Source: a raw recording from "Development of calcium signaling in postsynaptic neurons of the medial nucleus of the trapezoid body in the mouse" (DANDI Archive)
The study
The medial nucleus of the trapezoid body (MNTB) is a relay of glycinergic neurons in the auditory brainstem, each driven by a giant glutamatergic synapse, the calyx of Held. The authors image calcium in brainstem slices from mice aged one day to three weeks, spanning hearing onset at about day 12, while giving receptor agonists or trains of electrical stimuli, and ask how calcium signalling through these receptors changes with age.

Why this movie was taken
It is one of many recordings, here with NMDA (agonist of NMDA-type glutamate receptors) on a slice from a female mouse at postnatal day 14. Widefield GCaMP fluorescence brightens as calcium rises. Left: fluorescence, not corrected for bleaching. Right: change from each pixel's level in the first 40 s, roughly corrected for bleaching (dark grey none, black -10.1%, white +30.3%). There, paired light and dark edges suggest tissue movement, slowly darkening cells may be bleaching, and bands or uniform shifts may be optical. Motion is not corrected. The clip has 100 frames, about 6 s apart, from 0 to 594.9 s; every second raw frame is shown, binned 4x4. NMDA times and dose, and the spatial scale, are not recorded. The view may be rotated or mirrored.

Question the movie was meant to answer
Does calcium in MNTB neurons at this age change when NMDA is applied and, if so, when and in which cells?

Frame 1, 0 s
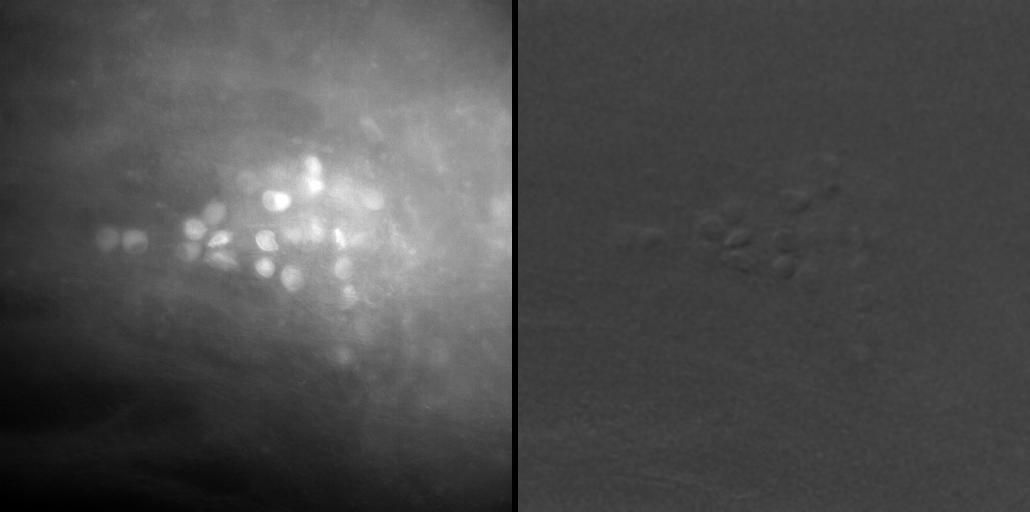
The MNTB principal neurons are resting before any visible calcium response: a cluster of about twenty rounded somata stands out by GCaMP fluorescence, while the change signal is almost flat, with only faint paired edges that suggest slight tissue movement. Each principal neuron normally receives one calyx of Held wrapped around its soma; glutamate from the calyx opens AMPA and NMDA receptors, and the neuron fires with precise timing and releases glycine onto other auditory nuclei. The calyces are unlabelled here, so only the postsynaptic side can be read.

Bath NMDA should act directly on receptors on these neurons, though in rat pups it also acts on receptors in the calyx and reduces its glutamate release [PMC5541344]. Calcium could enter the neurons through the receptors themselves and, if the cell depolarises enough, through voltage-gated channels; magnesium block would limit entry at rest. After hearing onset these neurons are reported to use mainly GluN2A and GluN2C subunits [PMC5541344]; receptors containing GluN2C are generally less sensitive to magnesium. A response at P14, two days past hearing onset, is therefore plausible, though it may be modest or uneven.

The somata already differ in brightness. Some are bright and filled throughout, while others are dim or show only a faint rim, probably because sensor expression, depth and resting calcium vary. A very bright, filled cell could also be overloaded or unhealthy, so brightness alone does not show activity.

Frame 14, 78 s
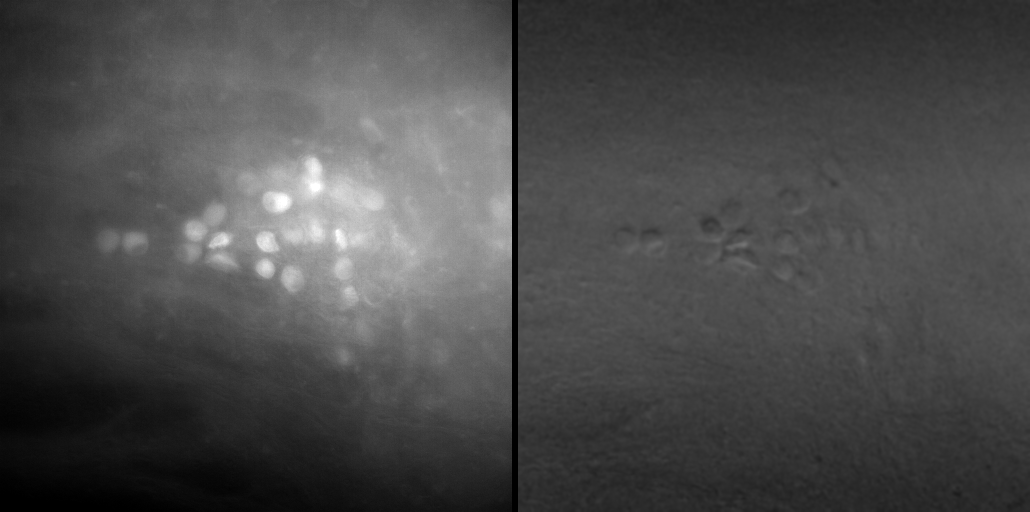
The principal neurons stay at rest through the first 78 s: no soma brightens throughout its body, as a calcium rise should make it do. Instead, most somata gradually gain a dark edge on one side and a light edge on the opposite side, in the same direction from cell to cell, so the slice is probably drifting slowly. The faint, broad brightening between darker bands crosses cells and neuropil alike and is more likely optical than neuronal.

One soma in the tight cluster darkens across most of its body from about 54 s. Bleaching, perhaps combined with the drift, explains this more simply than a real fall in calcium, though the frames cannot exclude one.

Quiet cells make sense here. Slicing removes the cochlear drive, and in other work low-threshold potassium channels hold these neurons near rest, which also favours magnesium block of NMDA receptors. Either NMDA has not reached the cells or it has not yet raised calcium detectably.

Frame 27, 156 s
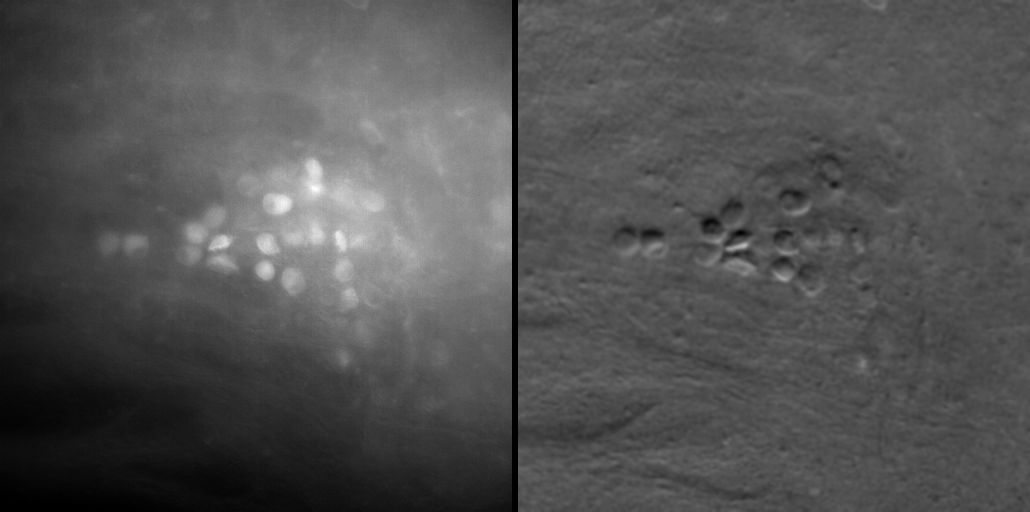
The principal neurons still show no convincing calcium rise. The edges around their somata grow much stronger from about 132 s, dark on one side and light on the other in the same direction from cell to cell, and the fibrous texture of the surrounding tissue emerges in the same way. Calcium entry would not shift cells and fibres together, so the slice is moving faster than before, perhaps with some focus change. A change in bath flow could cause this. Swelling from NMDA-driven ion and water entry is possible, but nothing here identifies it.

Several somata also darken across more of their bodies, most strongly the one noted earlier, which fits bleaching plus movement better than a shared fall in calcium.

One dim soma below the main cluster gains a small, persistent bright spot. It could be a local calcium rise, but with the rest of that soma unchanged, a structure moving into focus is likelier. Whether NMDA has arrived remains unknown.

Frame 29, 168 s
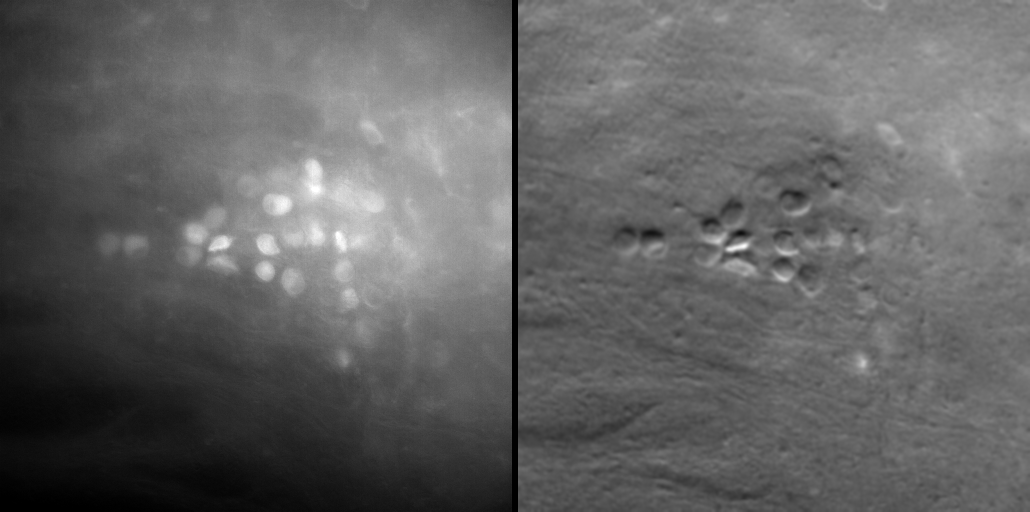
Calcium probably begins to rise in the tissue here, first outside the main cluster of principal neurons. By 162 s an elongated cell at the edge of the cluster brightens throughout its body, with no matching dark edge, and a thin oblique structure farther out, perhaps a process, brightens with it. By 168 s both are about 12% brighter than at 150 s, even before bleach correction. Drift does not explain this, and the timing would fit NMDA arriving, though the application time is unknown.

The surrounding neuropil brightens too, by about 9% on that side, while the darkest tissue on the opposite side hardly changes. A simple change in illumination would lift all tissue together, so calcium in dendrites, axons, glia or out-of-focus cells is a better explanation; a local optical effect of changing the bath solution remains possible.

Several somata in the cluster begin to brighten by 168 s, including the darkest one, but on average they gain no more than the haze around them, so a somatic response is not yet distinct. The bright spot below the cluster intensifies beyond its surroundings even when the tissue's drift is followed, making calcium entry into that soma more plausible than I suggested earlier. The elongated cell's identity is uncertain; it may be a neuron with stronger NMDA receptor currents.

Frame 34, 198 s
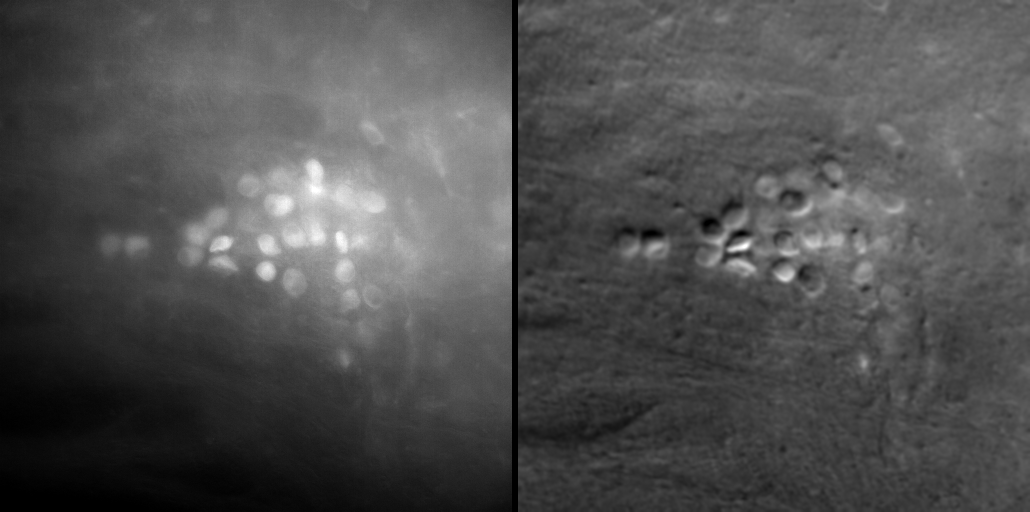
Calcium now probably rises in most of the principal neurons. From about 174 s, somata across the cluster brighten across their bodies, the two central neighbours and one at the upper edge among the clearest. A dim soma on the cluster's upper flank and others lower down become clearer by 186 to 192 s. Followed through the drift and without bleach correction, most somata are 3 to 10% above their level just before the rise, and about half now exceed their own surroundings by more than before. A focus change could sharpen some of them, but would not readily brighten somata and neuropil together.

The rise reaches cluster somata about 5 to 15 s after the tissue outside, which fits NMDA washing into the slice and opening receptors as magnesium block weakens with depolarisation; voltage-gated channels may add calcium. Several somata of the tight cluster take part, although their dark edges, left by displacement, hide it. A few, such as a large one along the lower edge, gain nothing. Receptor density, depth, focus or drug access could differ between cells.

The elongated cell and the haze lose raw brightness from about 180 s, but even the darkest tissue dims by several percent, so much of this loss is optical. The elongated cell still stands out from its surroundings much more than before 156 s, so its calcium may remain raised.

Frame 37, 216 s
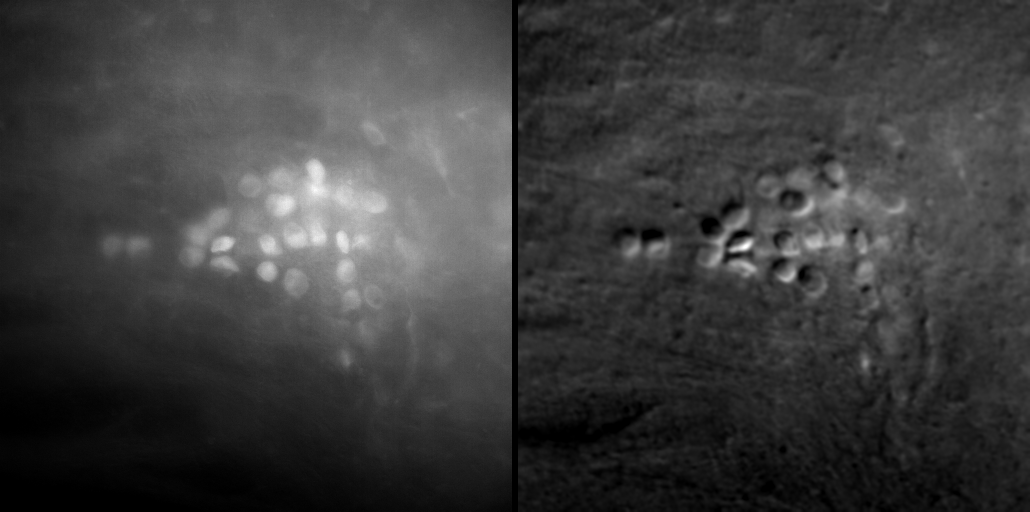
The calcium rise in the principal neurons stops growing, but most responding somata still hold it at 216 s. The central pair stands out from the tissue around it as strongly as at 198 s or more, and the dim soma on the upper flank, though past its peak, remains well above its starting contrast.

Most of the apparent collapse between 198 and 216 s is not cellular. Somata, fibres and the darkest cell-free tissue dim together, with a 3% drop in one step at 204 s, so an optical change explains it better than calcium leaving every cell at once. A bright soma along the lower edge loses more than the field does, and its brief gain is gone by 216 s; faster clearance is possible, and so is defocus. Where calcium stays up, continuing NMDA-driven entry probably still offsets the pumps, exchangers and mitochondria that clear it.

The slice also changes its direction of drift at about 186 s, moving sideways and faster, by about a tenth of a soma width between 186 and 216 s. The light and dark edges therefore realign around each soma, and parts of the fixed-position change signal now compare one piece of tissue with another.

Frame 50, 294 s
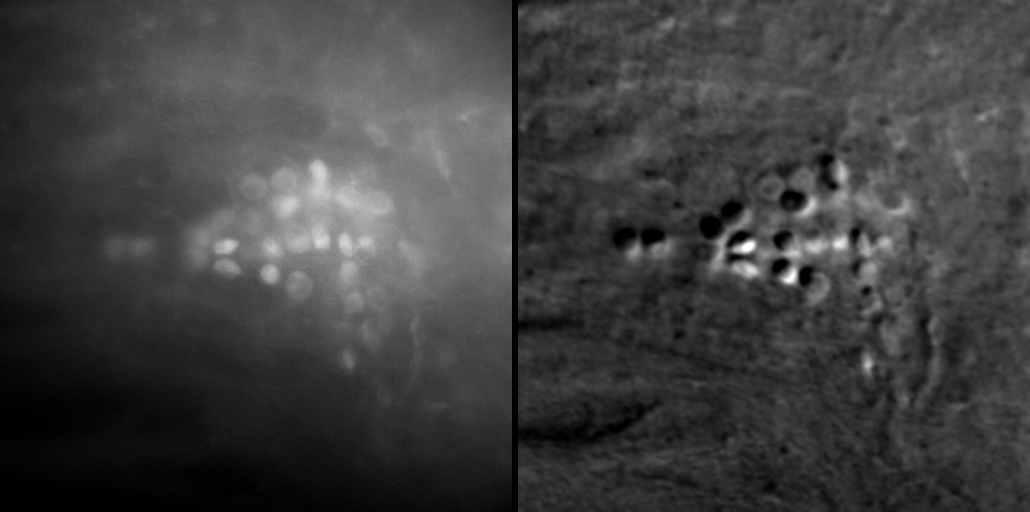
The calcium response of the principal neurons declines between 216 and 294 s: most somata lose most of the extra brightness they had gained over their surroundings. One of the central pair falls nearly to its earlier contrast, while its neighbour keeps its gain. Pumps, exchangers and mitochondria probably now outpace a shrinking entry, as NMDA washes out or receptors desensitise, though a change in focus also lowers contrast and the frames cannot separate these.

Movement continues, now diagonally, by nearly a fifth of a soma width over this interval, so the dark and light edges strengthen together. Bright neighbours shifting into the space between the central pair add to their light patch in the change signal.

The outlying pair and the darkest somata at the near end of the cluster darken further and blur in the raw fluorescence, while several other neurons stay distinct. That part of the slice is probably leaving the focal plane, so I leaned too heavily on bleaching for the darkest soma. Swelling, tissue relaxation or bath flow could move it.

The spot below the cluster persists and travels with the tissue, so it belongs to a soma that is also coming into better view. The faint general lightening at 294 s spans cells and fibres alike, so it is probably optical.

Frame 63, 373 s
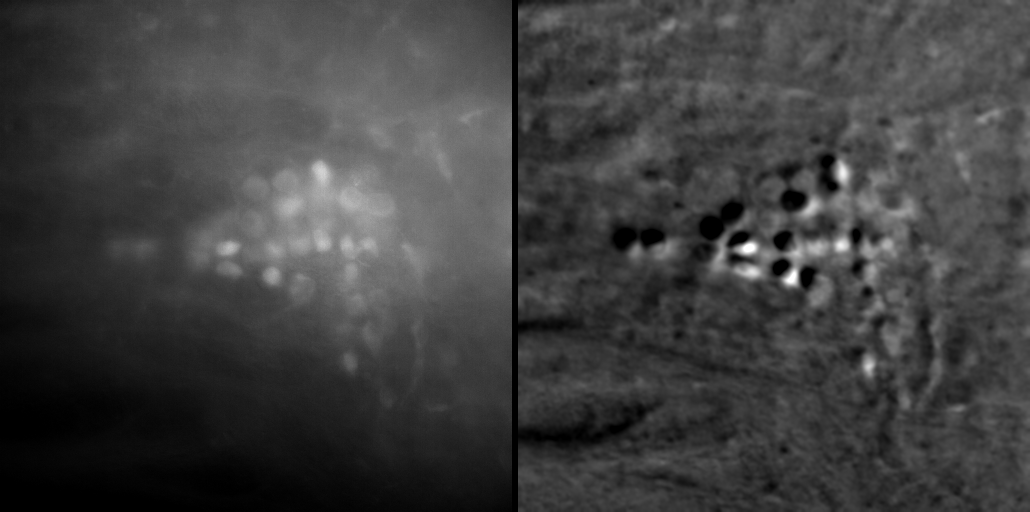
The principal neurons show no new calcium rise between 294 and 373 s, and what remains of the response keeps fading. Both cells of the central pair lose contrast with their surroundings, one passing below its resting contrast and the other returning close to it. Slow calcium clearance, with pumps and exchangers outpacing any remaining entry, could explain this, but so could a change in focus. Nothing suggests a second wave of NMDA receptor activation or a growing calcium overload.

The tissue keeps creeping in the same diagonal direction, and the dark sides of many somata broaden. Two somata on the upper flank also lose their pale-centred outline and look more evenly filled, without a clear gain in brightness. GCaMP is usually kept out of the nucleus, so the focal plane has probably moved off their nuclear level; sensor entering the nuclei of unhealthy cells, which injured slice neurons can show [PMC11232372], is possible but less likely. The large elongated profile nearby blurs too, which also fits a focus shift.

The general lightening at 294 s is gone by 306 s and flickers back by 312 s, supporting an optical origin.

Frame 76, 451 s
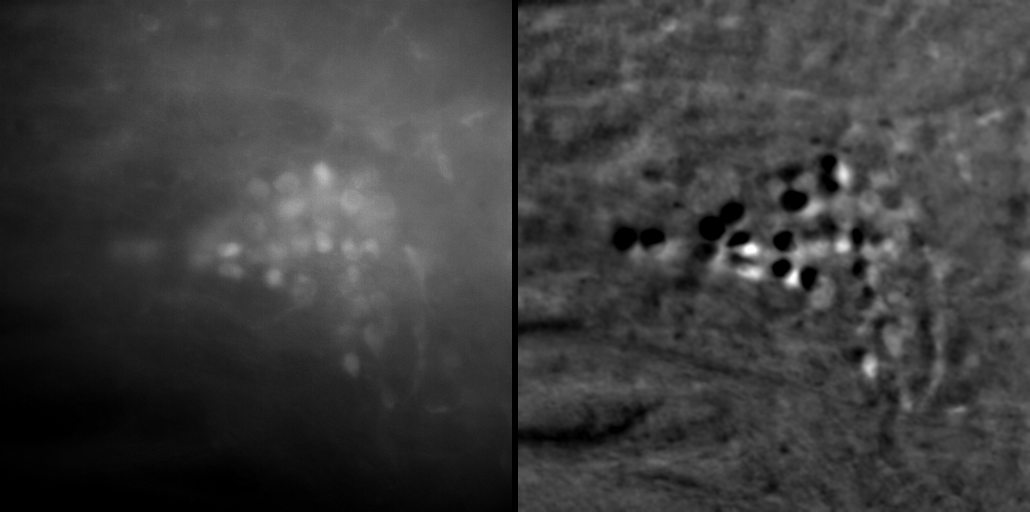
The principal neurons show no new calcium rise between 373 and 451 s: no soma brightens throughout its body, and the pattern of light and dark edges changes little. The tissue nevertheless still creeps diagonally, by about a tenth of a soma width in this interval, more slowly than before but without stopping. The raw fluorescence declines gently across cells and background, including the bright soma at the cluster's upper edge, which fits bleaching and defocus better than a shared fall in calcium.

The central pair still looks bright in the change signal while a dark margin strengthens along one side of it. Followed with the moving tissue, however, both cells have lost their extra contrast, one falling well below its resting contrast. Displacement therefore explains the pair's late brightness, and a large sustained calcium elevation is unlikely in them.

The spot below the cluster keeps a modest excess over its surroundings, again favouring a soma shifted and brought into focus. These neurons show no sign of progressive calcium overload, but this cannot establish whether NMDA is still present.

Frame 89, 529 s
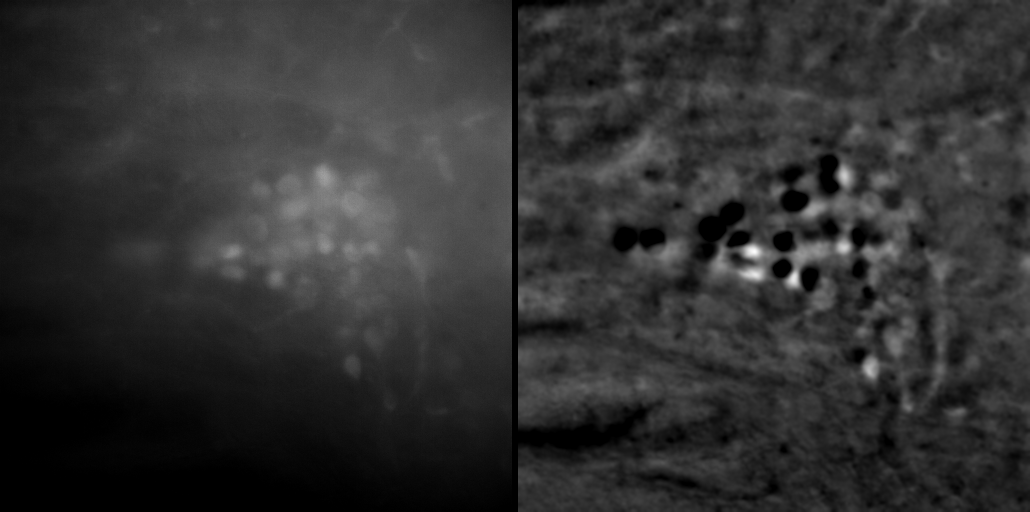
The principal neurons show no new calcium rise between 451 and 529 s. The dark and light edges around the somata look nearly unchanged and no cell brightens throughout its body, yet the tissue keeps drifting at about the same pace as in the preceding interval, another tenth of a soma width. Brief darkenings at about 517 s and again at 529 s, with recovery between them, cross cells, fibres and empty neuropil together, so they are probably flickers in illumination rather than a shared fall in calcium.

One ring-like soma on the cluster's lower edge becomes fainter in the raw fluorescence and loses some of its relative brightness. Calcium clearance could do this, but many somata now blend further into their surroundings as they bleach and leave the focal plane. The central pair and the spot below the cluster persist in the change signal, as displaced structures would.

These neurons are therefore probably back near resting calcium, although defocus could hide a small elevation. A second NMDA response is not evident, but without the application times this steadiness cannot distinguish washout from weak or desensitised receptors.

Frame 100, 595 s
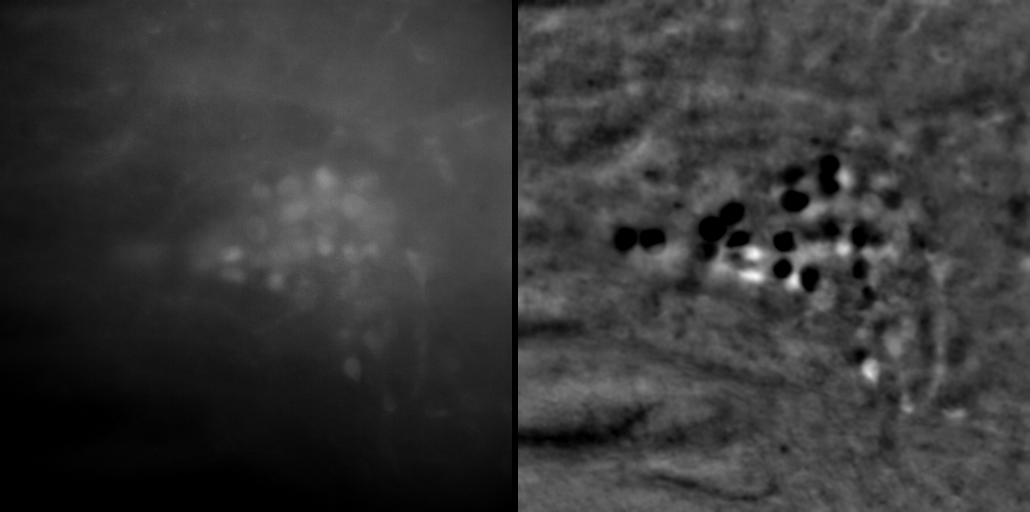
The principal neurons end the recording without a further calcium rise: between 529 and 595 s no soma brightens throughout its body. The slice is still drifting, by about another tenth of a soma width, now mostly back along its initial direction. The tissue has moved most of a soma width since the start, so the change signal at a fixed place compares one cell with what used to lie beside it. The slight lightening toward 595 s spreads through tissue with few visible somata, so it is probably optical or a product of the bleach correction. The spot below the cluster still has a dark partner on the side the tissue moved away from, so its late brightness is mainly displacement; its brightening at 168 s, which came with the surrounding tissue, may still have been calcium.

The best candidate for an NMDA response remains the rise that began at about 162 s, first outside the cluster, then in most of the principal neurons by 174 to 198 s, and declined over the next one to two minutes. It is small, at most about a tenth of each cell's brightness. Magnesium block, modest receptor numbers, poor drug access or out-of-focus light could all keep it small, and one uncorrected recording cannot choose between them.

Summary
MNTB principal neurons normally fire when a calyx of Held releases glutamate onto them. Bath NMDA acts directly on their receptors, which admit calcium if magnesium block allows; depolarisation can then add calcium through voltage-gated channels, and pumps and exchangers clear it. From 0 to about 156 s the somata showed no convincing calcium rise, while the slice drifted, faster from about 132 s. At 162 to 168 s an elongated cell, a thin process and the surrounding neuropil brightened. Between about 168 and 198 s most principal neurons brightened in place, by about 3 to 10% when followed through the drift. A field-wide dimming, including a 3% step at 204 s, then made the response look as if it had ended, but many somata still stood out from their surroundings at 216 s and lost this mainly by 294 to 373 s. No second rise followed by 595 s. The slice never stopped moving and ended most of a soma width from where it began.

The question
Calcium probably does change. A small rise begins at about 162 s, first outside the main cluster, reaches most visible principal neurons by 174 to 198 s, and declines over the next one to two minutes. A few somata, such as a large one along the lower edge, show none. Confidence is high that fluorescence rises in many cells, because it survives tracking the cells and needs no bleach correction, and moderate that this is calcium. Three other P14 NMDA recordings from the same study were compared: two also begin to brighten at about 160 to 175 s, and the third rises more weakly and less sharply. Theirs peak later, at about 200 to 265 s. This supports a common trigger, probably NMDA, but no recording without NMDA was available, and the application time is unknown. Size and duration are uncertain because focus was changing. The deep darkening of most somata by 451 and 595 s reflects displacement, defocus and bleaching, not falling calcium.

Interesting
First, the neuropil and elongated cell brightened about 5 to 15 s before most principal somata. Calcium could have risen first in dendrites, glia or another cell type, or NMDA could have reached that tissue first. The darkest tissue hardly changed then, so a simple illumination change is unlikely, and two of the other P14 slices also brighten early beyond the somata; a local optical effect of solution exchange is still possible. Confidence in the order is moderate, in the cause low. Two-photon imaging with a cell-type marker, a calcium-insensitive reference and the NMDA blocker APV would test it.

Second, the slice moved faster from about 132 s, before the response, and changed direction at about 186 s, during it. NMDA-driven swelling could push tissue out of focus, but bath flow fits as well, especially for movement that came first. Confidence in the movement is high, in swelling low. Comparing vehicle with NMDA, with and without APV, while tracking soma volume in registered z-stacks, would separate them.

Third, a long curved structure beside the cluster became distinct by 216 s and persisted to 595 s. It may be a neuronal or glial process or a vessel edge brought into focus. Its presence is clear, its identity is not. Vessel and glial labelling, or filling a neighbouring neuron with dye, would identify it.

